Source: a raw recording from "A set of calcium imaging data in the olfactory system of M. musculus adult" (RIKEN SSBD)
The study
In vivo two-photon GCaMP imaging (Olympus FV1000) of the adult mouse olfactory system, from sensory neurons to mitral/tufted (M/T) cells. The collection was made to compare activity during nasal airflow (natural breathing, artificial sniffing or continuous flow) and during odors at several dilutions.

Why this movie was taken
It is one of several repeats at different airflow rates in the same field (anterior4); this is rate 100 (probably mL/min), trial 4. It shows M/T cell dendrites in olfactory bulb glomeruli; the GCaMP variant is not recorded. Both panels show the same 509 x 509 µm field, 1.99 µm per pixel. Left: fluorescence in gray, fixed contrast, lightly smoothed. Right: dF/F against the mean of 0-9 s (4 µm blur): black no change, red +30%, yellow +80%, white +150% or more, blue -25%, cyan -50%. There are 104 frames, 0.429 s apart, 0.0 to 44.2 s of a 45 s recording. Stimulus times are not recorded; an onset near 13 s is only inferred from sampled trials of the series, and the end is unknown. Limits: 3-frame running mean, no motion or bleaching correction, detector offset not subtracted; sniffs are not resolved, and fast flicker or banding may be aliasing.

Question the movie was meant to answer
Does M/T dendrite fluorescence in the glomeruli change during nasal airflow at this rate, and if so where, when and in which direction?

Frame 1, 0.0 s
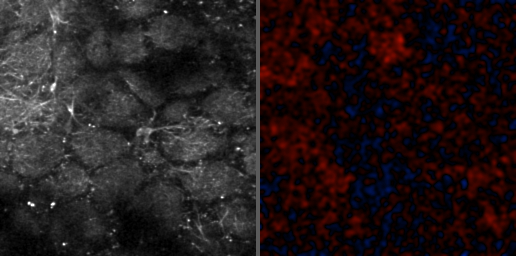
The M/T cells here spread their apical tufts through olfactory bulb glomeruli, seen as rounded patches of GCaMP-labelled neuropil roughly 100 µm across, with darker gaps where label is sparse. A few bright cell bodies sit at glomerular borders, and one sends a branching dendrite straight into its neighbouring glomerulus, so these are probably superficial tufted cells.

From other work, each glomerulus collects axons from sensory neurons expressing one odorant receptor. Those axons release glutamate onto the tufts, calcium enters the dendrites, and GCaMP brightens. Periglomerular and short-axon cells inhibit the same circuit, so M/T calcium can also fall. Sensory neurons can respond to air pressure as well as odor (PMC8007577), so airflow alone could drive certain glomeruli and, through inhibition, suppress others. The trial tests this at one flow rate.

The network now appears to be at rest or spontaneously active, before the inferred airflow onset. Most neuropil lies near its baseline mean in a fine mosaic that is largely noise. One glomerulus is modestly elevated, averaging about +10%, and a neighbouring group is weakly raised, while another patch is slightly low. The single raised glomerulus could reflect ongoing breathing-related input. The broad weak elevation is less telling, because most other trials of this field also start slightly bright, as early bleaching or a settling recording would produce. Resting brightness also reflects GCaMP expression, so it does not rank activity.

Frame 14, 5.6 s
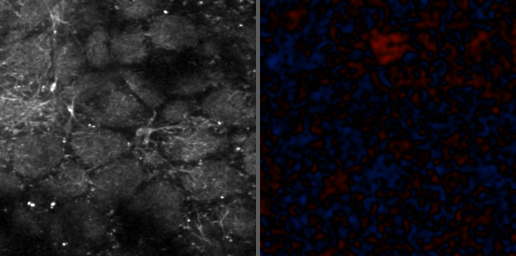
M/T tufts are fluctuating spontaneously, glomerulus by glomerulus, before the inferred airflow onset. The glomerulus that was raised at the start lost its signal within about a second, sank slightly below baseline, then rose again to roughly +8-10% by 5.6 s. Its neighbours did not rise with it. Bleaching cannot produce that return, and the match to one glomerulus's outline argues against whole-field motion. Its tufts probably received a burst of shared input, perhaps from breathing-driven sensory axons or from synchronised firing of its own sister M/T cells, but unresolved sniffs leave the source open. Stripes within the patch may reflect aliasing of faster activity.

Other glomeruli swing downward in the same period. The one directly below the glomerulus with the branching dendrites, and a small one above it, each dipped by about 7-9% at roughly 1-2 s and were back near baseline by about 3.5 s. Tufts therefore carry some resting calcium that can be withdrawn without any stimulus, by a lapse in sensory input or by local inhibition. The weak elevation beside the long vertical dendrite also vanished and dipped slightly; being shallow and widespread, it could partly reflect early bleaching. Any airflow response must exceed this spontaneous range of about 10% either way.

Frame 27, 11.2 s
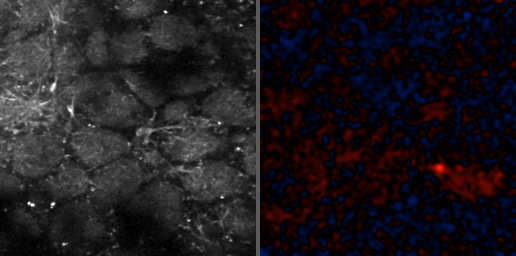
Activity has moved to other glomeruli, still before the inferred airflow onset. The glomerulus active at 5.6 s was back near baseline by 6.4 s. At 7.3 s a weak rise spread across many glomeruli, perhaps from shared breathing-related drive, though slight brain movement could also do this. Two units then stayed raised: a small glomerulus above the one with the branching dendrites, which peaked near +10% at about 9.4 s and then eased, and the large glomerulus directly below it, which held roughly +5-10% from 7.3 s through 11.2 s.

At the border of that large glomerulus, a bright spot developed from 10.3 s where a labelled process enters, and by 11.2 s it reached about +35%, well above the tuft signal. This is probably a tufted cell's primary dendrite or soma, its calcium rising through spiking driven by the tuft. Another glomerulus swung from weakly low at 9.4 s to raised at 10.3 s, so neighbours do not act in unison. About four seconds of elevation suggests repeated bursts or prolonged input, but an earlier airflow onset cannot be excluded.

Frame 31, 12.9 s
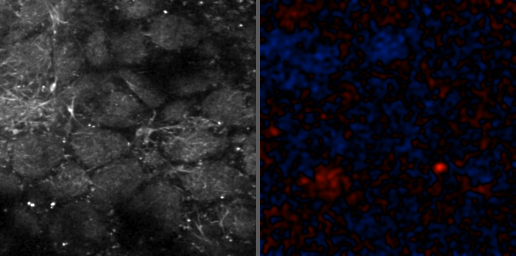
Activity in the tufts has been handed from one glomerulus to another, while a cell-body-sized source has outlasted the neuropil beside it. The large glomerulus below the one with the branching dendrites stayed raised through 11.6 s, faded over the next second and is now at baseline. The spot at its border peaked near +40% at 12.0 s and has eased to about +30%, compact and round. That favours a tufted cell soma or thick primary dendrite, whose larger volume probably clears calcium more slowly than thin tufts, although continued firing is possible. A labelled soma near the field's edge stays weakly raised, by about 10%, as the elevation around it disappears.

A smaller glomerulus became distinct at 12.4 s and now holds about +10% within its own outline, probably from fresh shared input. Meanwhile two upper regions, one matching a single glomerulus, have dipped about 5-8% since 11.6-12.0 s. Lower sensory drive or lateral inhibition could explain this, as could slight focus drift. These mixed, modest changes still resemble spontaneous activity, so no airflow response is evident yet.

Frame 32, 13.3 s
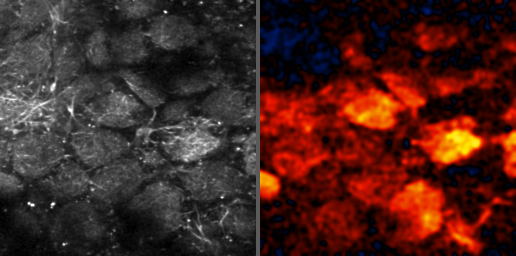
The M/T network has switched from scattered fluctuations to a strong, near-synchronous response, consistent with the inferred airflow onset. Within one frame, the glomerulus with the branching dendrites rose to about +70-80%, and several others reached roughly +40-60%. The signal fills individual glomerular outlines and the raw neuropil brightens too, so motion or bleaching is an unlikely cause. Glutamate released by airflow-activated sensory axons probably drives calcium into the tufts, although a sniff or odor contaminant could contribute. Frame averaging blurs the exact onset and first amplitude.

The response is selective: broad left-hand neuropil rises more weakly, and some neighbouring glomeruli stay near baseline. Among these is the large glomerulus directly below the strongest one, which was spontaneously active until 11.6 s. The upper-left region keeps its earlier dip, so airflow need not have caused it. The soma beside the strongest glomerulus hardly changes while the tufts light up, suggesting mainly dendritic input, perhaps from other cells. The compact border spot, fading since 12.0 s, is down to about +20% and hard to tell from the tissue lighting up around it. That gradual loss still fits slow somatic calcium clearance.

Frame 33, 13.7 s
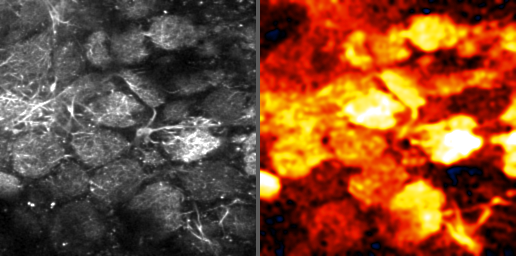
The airflow-associated response is strengthening and recruiting more of the M/T network. The glomerulus with the branching dendrites, the central one and the left-edge one approach or reach +150%, with the right-edge tufts close behind near +100%, while the upper-left dip has reversed to a weak rise. Whatever lowered that region was overcome, probably by fresh sensory input. Frame averaging can stretch an abrupt onset into this two-frame climb.

Glomeruli do not simply scale together: the glomeruli at the top of the field go from within about 15% of baseline to roughly +60-100%, whereas the central one climbs from about +50% to +130%. For these upper glomeruli, earlier line scanning could create much of the apparent lag. The glomerulus below the central one rises from about +15% to nearly +60%, only slightly behind in proportion, so later recruitment through weaker sensory drive or external tufted cells is possible there but weakly supported. A few glomeruli remain nearly flat, preserving selectivity.

Calcium now rises along the stem dendrite from the diagonal glomerulus up to the border soma's near side, while its lower edge rises much less. This weakens my earlier reading of purely dendritic input; spiking may now contribute.

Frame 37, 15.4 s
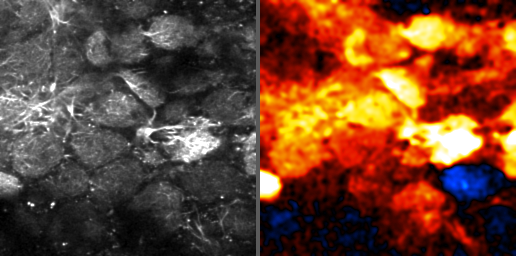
The airflow-associated response has peaked and split into sustained excitation, decline and suppression. Most responding glomeruli reach their maximum at about 14.2-14.6 s, then fade: the central one drops from above +150% to near +90%, and the lower ones to about +35-40%. The glomerulus with the branching dendrites and the one at the left edge stay near the top of the range. Because decay differs between glomeruli, it is not simply GCaMP kinetics; sensory adaptation, inhibition or sniff timing could each contribute.

Meanwhile the glomerulus directly below the strongest one, nearly flat at first, begins to sink at about 14.6 s on its side nearer the border soma, and by 15.4 s averages -20%, about -25% in its core. This is the glomerulus that was spontaneously active from about 7 to 11.6 s, so its tufts plausibly had tonic calcium to lose. Inhibition from periglomerular, short-axon or granule cells probably removes it, though reduced sensory input could too; its confinement to one outline argues against motion. The same glomerulus falls by a similar 20-30 points at this time in three repeats at this flow, so the dip is tied to the stimulus, not to chance.

The border soma now shows strong calcium, continuous with its dendrites into the strongest glomerulus. That corrects my impression that it barely responds: it lagged, and probably spikes.

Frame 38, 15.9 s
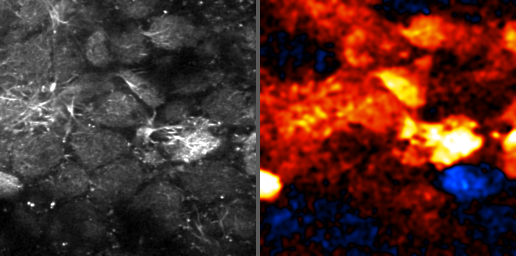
The M/T network is losing its broad excitation while a few glomeruli stay strongly driven, so the response is narrowing. In one frame interval the central glomerulus falls from near +90% to roughly +45%, the diagonal one drops to about +80%, and the lower ones slip to within about 10-20% of baseline. The upper-left region slips just below baseline again in patches, as it did before onset.

So many glomeruli falling together suggests a shared cause: an ebb in sensory drive, perhaps within a breathing cycle, or recruited inhibition. Adaptation could add to it, and frame averaging may hide a faster drop.

The strongest glomerulus keeps a core near +150% while its margins and the border soma weaken. The left-edge glomerulus still reads at the top of the dF/F scale, but its raw fluorescence has already lost about a quarter of its peak rise, so its drive is ebbing too, only more slowly. The suppressed glomerulus stays down, near -20% overall and -25% in its core, despite the wider fall. Its inhibition therefore does not simply track total network activity; local inhibition from its still-active neighbour or reduced sensory input could sustain it.

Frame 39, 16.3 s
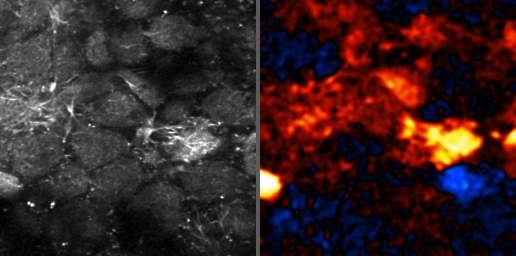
The broad excitation is still draining from the M/T network, and some tufts now undershoot baseline. The diagonal glomerulus falls from about +80% to near +45%, the central one from roughly +45% to +15%, and the strongest now weakens even in its core, to about +100-120%. The late-recruited glomerulus below the central one slips slightly negative, while the upper-left dip becomes broader and more continuous. Falling sensory drive probably explains the shared decline; recruited inhibition or loss of tonic input could push calcium below rest, although slight focus drift could contribute to shallow dips.

The suppressed glomerulus neither deepens nor recovers: it holds near -25% in its core and about -10% on its side away from the midfield. Its steadiness while the driven neighbour loses a quarter of its signal gives no sign of a moment-to-moment link between the two.

In the broad left neuropil, segments along labelled dendrites stay raised as the surrounding signal fades, perhaps because thicker dendrites clear calcium more slowly or suffer less background dilution. The left-edge glomerulus remains near the top of the dF/F scale, but its raw rise is down to about two-thirds of its peak.

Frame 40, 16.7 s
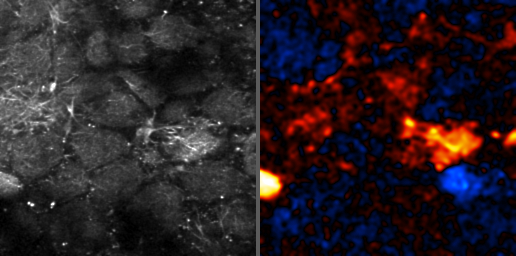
Much of the M/T network now looks as if its drive has stopped and calcium is simply being cleared. The diagonal glomerulus falls from about +45% to +15-20% and the central one breaks into patches near baseline. The central glomerulus has lost more than half of its signal at each step since 15.4 s, whereas the diagonal one lost about a third, then half, then some 60%. That acceleration suggests the diagonal tufts kept some input until about 15.9 s before clearance and GCaMP's off-rate took over. Continuing inhibition could also help, since the upper-left dip widens and shallow dips spread between glomeruli.

The strongest glomerulus weakens to about +60-70%, its dendritic strands standing out as finer neuropil fades. The border soma loses calcium on its lower side, but the side where the diagonal glomerulus's stem dendrite joins stays near +90%, despite that tuft's fall. Slow clearance in a thick compartment or continued firing could explain this.

The suppressed glomerulus stays near -25% in its core while its driven neighbour keeps weakening, so slow inhibition or reduced sensory input is more likely than a direct link. At its border, the compact spot that was lit before onset stands out again at about +45%, having climbed since 15.4 s. The left-edge glomerulus is just coming off the top of the scale.

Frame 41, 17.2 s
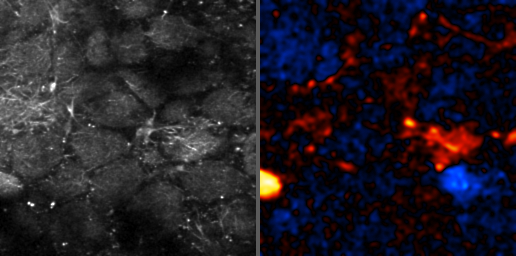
The strongly driven glomeruli are now losing their drive too. The one with the branching dendrites falls from about +60% to +30%, a larger fractional loss than in its previous two frames and close to the rate at which the diagonal glomerulus has been fading, now to about +8%. Its tufts were therefore probably held up by longer input and are only now left mainly to calcium clearance and GCaMP's off-rate. The left-edge glomerulus falls clearly on the dF/F scale, to about +115%, continuing a slower ebb already under way in its raw fluorescence.

Calcium lingers in thicker or denser structures: strands inside the strongest glomerulus stay above the tuft average, thin processes elsewhere remain raised, and the spot on the border soma weakens only slightly, to about +75%. Slow clearance or continued firing still fits.

The suppressed glomerulus stays near -25% in its core as its neighbour fades, further weakening any direct moment-to-moment link. Shallow dips spread across the midfield, suggesting that the network is undershooting its pre-airflow level, though slight focus drift could contribute.

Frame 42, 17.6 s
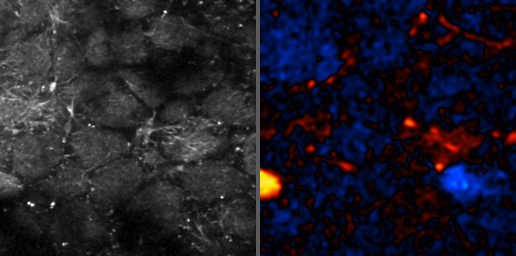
The airflow-associated excitation is now mostly calcium draining from a few M/T compartments. The glomerulus with the branching dendrites loses half its remaining signal, from about +30% to +15%, as fast as at the last step, so its tufts probably receive little extra input. The diagonal glomerulus breaks into faint patches near baseline. The spot on the border soma gives way further, from about +75% to +55%. Its smaller fractional loss fits slower clearance in a thick compartment, or firing that is tapering off. The left-edge glomerulus drops from about +115% to +87%, a quarter of its signal against half in the strongest one, so its drive is probably weakening but lasts longest.

The suppressed glomerulus holds near -25% in its core although its neighbour is nearly quiet, so persistent inhibition or reduced sensory input fits better than that neighbour's current activity. Shallow dips join across the midfield and upper glomeruli, extending the undershoot.

Thin processes near the upper right, which rose strongly with the tufts, have settled at about +20% and no longer fade. They do much the same at this time in other trials of this field, so chance drift is unlikely. Sustained calcium in these dendrites would fit, as would a small tissue movement that follows each response, for instance from blood flow.

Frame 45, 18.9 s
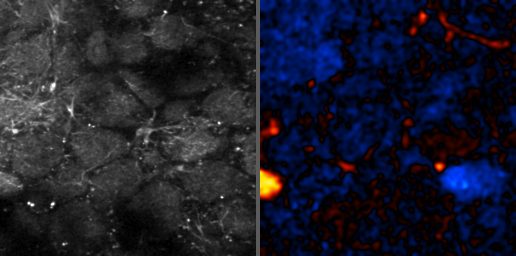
The M/T network has largely finished clearing its airflow-associated calcium and is settling into a state of one sustained glomerulus, residual activity and suppression. The strongest glomerulus falls more slowly now, from about +15% to within 5% of baseline, while the spot on the border soma drops from about +55% to below +20%; its lag therefore looks more like slow clearance or tapering firing than continued strong drive.

The left-edge glomerulus stops fading and holds roughly +80%, even edging up slightly by 18.9 s. Clearance alone would have lowered it, so its tufts probably still receive input.

Suppression spreads more evenly through the lower glomerulus, with its core still near -25%, and one upper-left glomerulus dips more distinctly, by about 13%. Lasting inhibition or reduced sensory input could explain both. The border spot between the driven and suppressed glomeruli, the same one that was active before onset, holds near +50%. It is raised while the tufts beside it are suppressed, so it probably does not simply follow that glomerulus; a tufted cell firing on other input would fit. It also lights up at this stage of the other trials, which ties it to the response. Another compact structure near the left edge brightens within about a second, possibly from independent firing, since it does not do so at this moment in the other trials.

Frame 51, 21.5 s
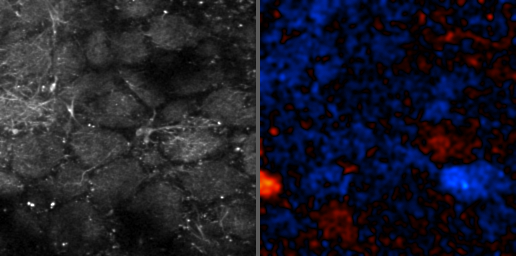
The M/T network is losing its last strong airflow-associated excitation while weaker glomerular activity returns elsewhere. The left-edge glomerulus eases from roughly +80% to about +40%. It takes more than two seconds to lose the half that other tufts lost in about half a second, so its input is probably tapering or adapting rather than stopping abruptly. A glomerulus near the bottom builds from 19.7 s to about +8%, and the one with the branching dendrites rises again to a similar level at the end. Renewed breathing-related or spontaneous input could drive both, as before airflow.

The lower glomerulus stays near -25% in its core, so its suppression is outlasting most of the excitation, while the dip beside the long vertical dendrite eases.

The spot on the border soma's upper side is gone, but a different spot on its lower side rises to about +30% at 19.7-20.2 s, probably another compartment or cell. It fades over the next second or so together with the compact spot beside the suppressed glomerulus, the left-edge spot and the thin upper-right process. A slight focus shift could link these losses. However, the border spot falls at about the same time in the other trials, and the left-edge spot does not rise with it there, so separate calcium signals ending close together remain plausible.

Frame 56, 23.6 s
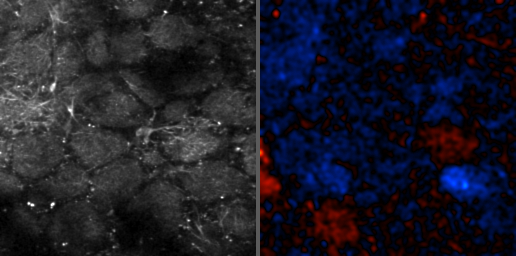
The M/T network loses its last strongly driven glomerulus and settles into weak, patchy activity. The left-edge glomerulus holds near +45% until about 22.7 s, then falls at an increasing rate to roughly +20%. That plateau and steeper drop suggest its tufts kept receiving input until late and are now mainly clearing calcium, rather than tapering smoothly as I proposed at 21.5 s. It collapses by about 24 s in other trials at this flow too, so its late input may end with the stimulus, whose end was not recorded. Just above it, a narrow strip at the field's edge climbs from faint to about +15-20%. This could be a separate glomerulus only partly in view; whole-field sideways movement is too small to bring in much new neuropil.

The glomerulus with the branching dendrites and the bottom one stay near +8-10% across their outlines, so their renewed input is sustained, though still within the spontaneous range. Suppression in the lower glomerulus retreats from its far side but remains about -20 to -25% in its core, perhaps as inhibition or sensory input recovers unevenly. A small midfield glomerulus also dips coherently, by about 10%.

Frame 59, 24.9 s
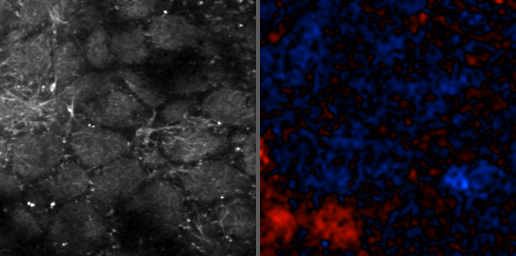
M/T activity is moving to new glomeruli rather than simply dying away. In the lower-left corner, a dim glomerulus that had been a few percent below baseline since about 15 s crosses it by 24.0 s and fills a rounded outline at roughly +20% by 24.9 s, while the bottom glomerulus beside it strengthens to about +14%. The corner glomerulus rises at the same moment in every other trial examined in this field, after a similar shallow dip, so this is a delayed part of the airflow response rather than spontaneous input or focus drift. Release from inhibition, perhaps as the airflow stops, would fit both its timing and the preceding dip, but the stimulus end is not recorded.

The glomerulus with the branching dendrites instead falls to near baseline, mostly by 24.0 s, so I was wrong to call its renewed input sustained. The left-edge glomerulus fades to about +6%, yet the strip above it holds near +15%, favouring a separate source.

Midfield and upper-left dips become shallower. The suppressed glomerulus eases over the same second to about -13% overall, about -16% in its core. Its relaxation as the left-edge tufts fall silent and the corner tufts rise suggests that one network change, possibly the end of airflow, underlies all three.

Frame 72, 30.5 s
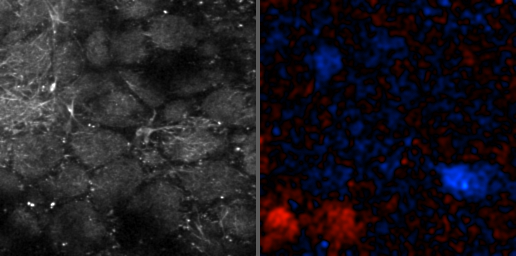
The M/T network is settling into persistent, opposite states in a few glomeruli while most tufts hover near baseline. The lower-left corner glomerulus peaks near +30% at about 26-27.5 s and still holds about +22%, and the bottom one stays at roughly +10-15%. They have stayed up for more than five seconds, longer than most pre-airflow fluctuations, which favours prolonged input or a delayed airflow effect. The strip above them fades to near baseline by 28.8 s.

The suppressed glomerulus eases to about -11% around 27.5 s, then sinks again through nearly its whole outline to about -20% by 30 s, so recovery at 24.9 s was only temporary. In the other trials at this flow it climbs back to near or above its baseline by 22-25 s and sinks much less by this time, so the second fall is probably a slow spontaneous change rather than lasting airflow inhibition. Its strongly driven neighbour stays near baseline meanwhile, so other circuits or another drop in tonic sensory drive are more likely sources.

The spot on the border soma's lower side lights up again briefly around 26 s, on its own, as independent firing would. The broad upper-left dip condenses by 28.8 s onto the glomerulus beside the long vertical dendrite, at roughly -7 to -10%. Such selective loss, as surrounding neuropil recovers, is not what bleaching would produce.

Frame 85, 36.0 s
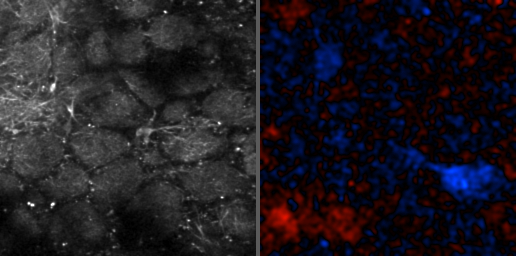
The M/T network is holding its opposed glomerular states rather than returning to rest. The suppressed glomerulus stays near -18 to -20% across most of its outline, a little deeper in its core, about 20 s after its dip first began. Calcium clearance and GCaMP kinetics are too fast to explain this, so lasting inhibition, a sustained loss of tonic sensory input or a slow shift in background drive is more likely. In other work, basal forebrain stimulation changes spontaneous M/T firing for 2-35 s (PMC3778317), so changes of this length need not come from airflow. By 36.0 s, a weaker dip of about 10% extends through the narrow neuropil toward the border soma, perhaps in dendrites of the same M/T cells or a small adjoining glomerulus. Fine stripes there leave aliasing possible.

The lower-left corner glomerulus keeps about +15-20% and the bottom one about +10%, now for over ten seconds, which suits prolonged input or disinhibition; slow focus drift cannot be excluded.

Smaller changes still come and go. The glomerulus below the central one and a neighbour dip about 5% from 33.5 s and largely recover by 36.0 s, while upper-left corner tufts rise to roughly +14% by 35.2 s, then weaken. These resemble spontaneous fluctuations, not a second airflow response.

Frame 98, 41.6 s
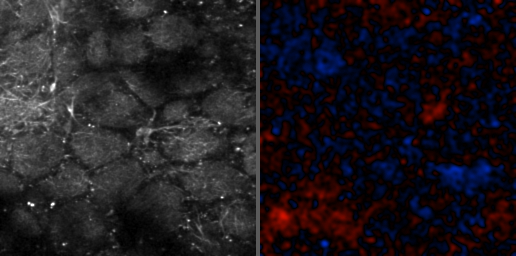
The suppressed glomerulus is at last regaining calcium, while brief activity passes through smaller units around it. It holds near -18% until about 37.8 s, then eases steadily to roughly -8% by 41.6 s, first along its lower side. Inhibition or lost sensory input is probably relaxing, and the remaining dip is no larger than this glomerulus's own fluctuation in the first seconds. It eased once before and sank again, so lasting recovery is unproven.

The small patch below the border soma, low at 36.0 s, swings to about +10% at 37.8-38.6 s and then returns to baseline while the suppressed glomerulus stays down. That independence favours a separate small glomerulus over dendrites of the same M/T cells. Another small glomerulus, above the once strongest one, rises to about +10% from 36.9 s, weakens by 38.6 s and returns by 39.9 s, suggesting repeated input.

The lower-left corner keeps about +15%, and the glomerulus above the bottom one joins at about +9% near 39.5 s before fading. The dip beside the long vertical dendrite persists, so recovery remains local.

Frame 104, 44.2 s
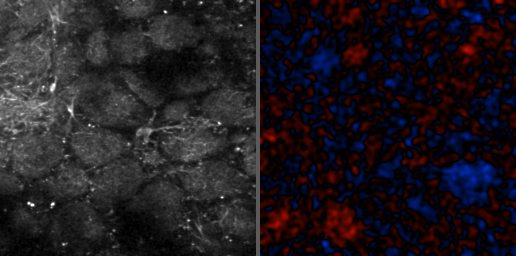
The M/T network ends the recording close to, but not quite at, its pre-airflow pattern, as small glomerular events pass over a few weak lasting changes. The suppressed glomerulus does not complete the recovery I noted at 41.6 s: its dip narrows around 42.5 s, then refills a rounded outline at roughly -10%. A residue of that size is about as large as its spontaneous swings, so it cannot be assigned to inhibition that began with the airflow.

The glomerulus above the bottom one rises to about +10% at 42.5-43.3 s and mostly clears by 44.2 s, while the small unit above the once strongest glomerulus weakens. A small oval glomerulus rises by nearly 10% from 42.9 s beside one still low along the long vertical dendrite, and its other neighbour dips only briefly. These opposite signs favour local circuit input over focus drift.

The corner and bottom glomeruli remain raised by about 10-15%. Overall, airflow-associated excitation was strong, selective and mostly brief, suppression was confined to one glomerulus and wore off unevenly, and a corner glomerulus joined late. Without recorded stimulus times, this trial alone cannot prove airflow caused any of these.

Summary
M/T cells send dendritic tufts into glomeruli, where sensory axons excite them and local interneurons inhibit them. GCaMP reports the resulting calcium. Before about 13 s, single glomeruli fluctuated independently, by about 10% either way. At 13.3-13.7 s many glomeruli rose nearly together, several approaching or exceeding +150%, and most peaked by 14.2-14.6 s. The broad response then drained at glomerulus-specific rates. By 17.2 s most tufts were near or slightly below baseline; the glomerulus with the branching dendrites faded by about 19 s. The left-edge one paused near +80% and then +45% before collapsing at about 23-24 s. Sensory adaptation, inhibition or different input durations could explain this spread.

Directly below the strongest glomerulus, another that had been weakly active from about 7 to 11.6 s was flat at first, began to sink at 14.6 s and averaged about -20% from 15.4 s. It eased to about -12% near 25 s, sank again to -20% by 30 s, and ended near -10%. The bottom glomerulus rose weakly from 19.7 s. A lower-left one dipped slightly after onset, then rose from 24 s to about +30%; both were still raised by 10-15% at the end. Smaller fluctuations continued elsewhere.

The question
Largely answered. M/T fluorescence clearly changes near the inferred onset: 13.3-14.6 s shows strong increases in selected glomeruli, including the branching-dendrite, central, diagonal, upper and edge glomeruli, while some neighbours stay nearly flat. The raw tufts brighten too, and the field shifts sideways by no more than about 0.5 µm. The decrease is clearest in one glomerulus, from 14.6 s onward; shallower dips elsewhere could include focus drift. Three other trials at this flow show the main excitation at the same time, and the same glomerulus falls by 20-30 points in each, so both are reliable and time-locked. The lower-left rise at 24 s recurs as well. Attribution to airflow itself still rests on timing: stimulus times are missing, no zero-flow control is shown, and an odor contaminant could contribute. Flow dependence was not tested here. Without offset subtraction, percentages should not be ranked between glomeruli.

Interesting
1. One glomerulus is suppressed while its neighbours are excited. The fall is repeatable, but its 20-30 s duration here is not: in the three other trials it climbs back to near or above baseline by 22-25 s. The early dip is therefore probably a stimulus-linked effect, from inhibition or lost tonic sensory input, and the later one a slow spontaneous change. I am confident of the early dip, not of its cause. Axonal calcium or glutamate imaging and local GABA receptor block would help separate these.

2. Excitation lasts about 3 s in many glomeruli but about 10 s at the left edge, and its end at 23-24 s coincides with the lower-left rise and the easing of suppression. All three could mark the end of airflow, with release from inhibition in the lower-left glomerulus. I am fairly confident of the timing, which recurs between trials, but the link to airflow offset is a guess. A recorded stimulus trace and trials of different duration would test it.

3. The border soma appears joined to dendrites from two glomeruli, and its calcium lags both tufts. It may be one tufted cell sampling two channels, or two overlapping cells. Confidence is low: from other work, an M/T apical dendrite arborizes in a single glomerulus (PMC2727791). Single-cell dye filling, a z-stack and faster imaging would decide.

